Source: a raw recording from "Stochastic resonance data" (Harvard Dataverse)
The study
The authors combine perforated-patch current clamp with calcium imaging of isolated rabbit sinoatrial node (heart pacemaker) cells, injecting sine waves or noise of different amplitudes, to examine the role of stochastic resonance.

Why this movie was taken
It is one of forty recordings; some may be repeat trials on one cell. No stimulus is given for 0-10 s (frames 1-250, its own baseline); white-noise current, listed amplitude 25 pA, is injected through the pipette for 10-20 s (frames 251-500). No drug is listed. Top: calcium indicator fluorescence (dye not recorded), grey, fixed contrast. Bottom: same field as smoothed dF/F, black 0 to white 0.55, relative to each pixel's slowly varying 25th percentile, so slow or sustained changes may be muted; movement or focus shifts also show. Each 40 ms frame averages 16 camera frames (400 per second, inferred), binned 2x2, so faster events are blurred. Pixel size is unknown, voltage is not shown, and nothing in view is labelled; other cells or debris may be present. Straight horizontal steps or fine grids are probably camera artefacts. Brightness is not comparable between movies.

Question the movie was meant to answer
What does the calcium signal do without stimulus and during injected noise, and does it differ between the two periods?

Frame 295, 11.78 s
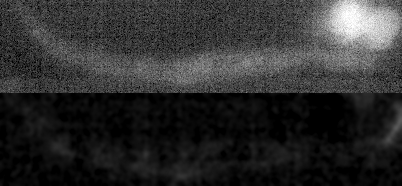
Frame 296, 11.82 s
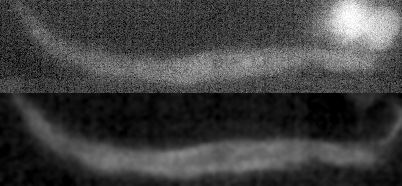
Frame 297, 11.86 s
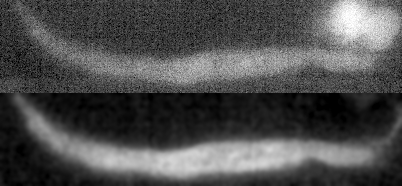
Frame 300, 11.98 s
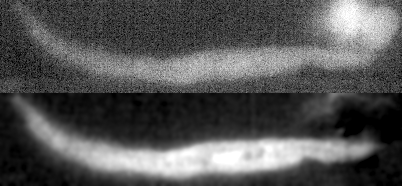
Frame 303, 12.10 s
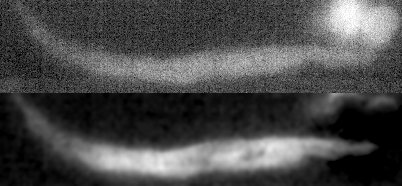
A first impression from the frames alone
A silent cell fires two near-identical full beats, both during injected noise, without settling into a rhythm. The frames show no strong transient in 10 s without stimulus. Whole-cell transients then start at about 11.8 and 15.6 s, rising along the full length within one 40 ms frame, reaching similar size and clearing over a similar time. Established knowledge: such near-simultaneous rises fit action potentials opening L-type channels. Inference: noise affects whether the cell reaches threshold, not how large the response is, as expected for an excitable cell resting near threshold. It then stays silent for the last 4.4 s of noise. Two chance beats would both fall in the noise half one time in four, so cause is unproven.

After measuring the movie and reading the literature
Quiet pacemaker cell beats twice during electrical noise
A heart pacemaker cell with no beat for ten seconds gave two almost identical whole-cell calcium pulses while random current was injected; its source paper already reports that noise wakes silent cells, and two beats in one recording cannot show that the noise caused these.

What cannot be tested comes first: voltage and injected current are not shown, the noise is not repeated, and no recovery period follows. The cause of the beats is therefore untested.

The beats themselves are real. In recording 612 a spindle-shaped sinoatrial cell gives no whole-cell transient in 10 s without stimulus and two in 10 s of noise, at frames 296 and 391. They peak at dF/F 1.42 and 1.45, last 299 and 307 ms at half height, and have nearly identical maps (r=0.99, amplitude ratio 1.000). In both, half-rise along the cell spans less than 20 ms. The same test finds median delays of 86 ms in recording 610 and 165 ms in 601, so a slow wave would have been seen. Averaging to 40 ms hides faster spread but cannot make a 300 ms doubling; background is steady, movement is at most 0.5 px, and no cell pixel saturates in the fluorescence panel. The cell is quiescent rather than inert: small events reach 3.8 baseline SD before noise and 4.0 SD after the second beat.

Whether noise caused the beats is less clear. Two chance beats would both land in the noise half one time in four. Of five other movies opened, one (574) is silent and then beats in noise. Another (595) gives five full beats of similar size, two before noise and three during it, so sparse beating needs no noise. Recording 610 shows the same cell, judged by its shape (centreline correlation 0.97, mirrored control -0.72), beating before any stimulus. The silence in 612 is thus a passing state. In 610 sizes varied both before (0.43-1.78) and during noise (0.26-1.72), so the rule that noise governs whether but not how large rests on one pair of beats and does not generalise, and neither does the reverse.

I judge a noise contribution about 65% likely, with coincidence in a slow, irregular firer as the main rival. More local releases were counted during noise, but negative excursions rose too before the first beat, so I do not claim it.

The finding is not new. The linked paper (PMC13174630) devotes a section and Figure 4 to dormant rabbit cells firing in noise, 21 of 24 at its lowest amplitude, and Figure 7C to simultaneous calcium and voltage. Its figures were unavailable, so whether 612 is plotted is unknown. Silent and irregular cells with a proposed stochastic-resonance role (PMC8259512) and dormant cells woken by cAMP signalling (PMC8063038) were described earlier. What remains is one ordinary example, and a caution that one 20 s trial proves little.

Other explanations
1. Very slow spontaneous firing, noise coincidental (about 30%). For: in 595, 5 beats of 1.78-1.98 at 4.1-5.2 s intervals, 2 of them before noise; chance 1 in 4; 612's cell was spontaneously active in 610. Against: 11.8 s without a beat, then a 3.8 s interval, does not fit a regular slow rhythm. An irregular one is not excluded. 2. State change or rundown between trials explains the silence (likely, and compatible with either cause): 610 events last about 145 ms at half height, 612's about 305 ms. Trial order is inferred from numbering; an unlisted drug cannot be excluded. 3. Propagating calcium wave (under 5%). Against: spread under 20 ms in 2 of 2 beats, with a test that detects delays of 50-190 ms elsewhere. A local rise at frame 390 before beat 2 (x about 120-160) has no match at frame 295, so a local trigger is neither shown nor excluded. 4. Movement, focus, illumination, averaging or normalisation artefact (under 1%). Against: the checks in the observation details; dF/F values come from the fluorescence panel, not from the percentile-normalised panel. Averaging of 16 frames can hide delays below 40 ms and makes the rises look more simultaneous, but cannot create a 300 ms doubling of signal.

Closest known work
Nearest: PMC13174630, opened. Same preparation, protocol and effect. Different: the text read does not remark on equal calcium-transient size, and the Figure 4 caption says that noise-triggered AP amplitude varied substantially between cycles, especially at larger noise. Left as new: nothing beyond one example with an equal pair. PMC8259512, opened in passages: sinoatrial myocytes that are silent, subthreshold, irregular or regular, with a proposed stochastic-resonance role; no injected noise in the passages read. PMC8063038, opened in passages: dormant guinea-pig cells awakened by isoproterenol or cAMP; 8 time controls did not start firing. PMC9059386 and PMC9780451: seen in search only.

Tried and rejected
More local calcium releases under noise: z>4 rate 1.3/s in baseline, 3.6, 2.6 and 2.95/s in three noise windows, but the first noise window also has 2.4/s negative excursions (0.1/s in baseline), windows last only 1.7-3.0 s, two follow a beat, and the paper reports the effect; not claimed. Local start of beat 2 at frame 390: no match at frame 295; not claimed. Same cell in 610 and 612: active-area correlation 0.945, but mirrored control 0.82, so weak alone; resting-image correlation only about 0.52; detrended centreline 0.973 and width 0.916 against -0.72 and -0.57 for the mirror, plus notch and bend by eye; accepted. The automatic mask and peak finder count local releases as peaks in 601 and small events in 595 (7 at a lower threshold, 5 full beats), so these were not used as beat counts.

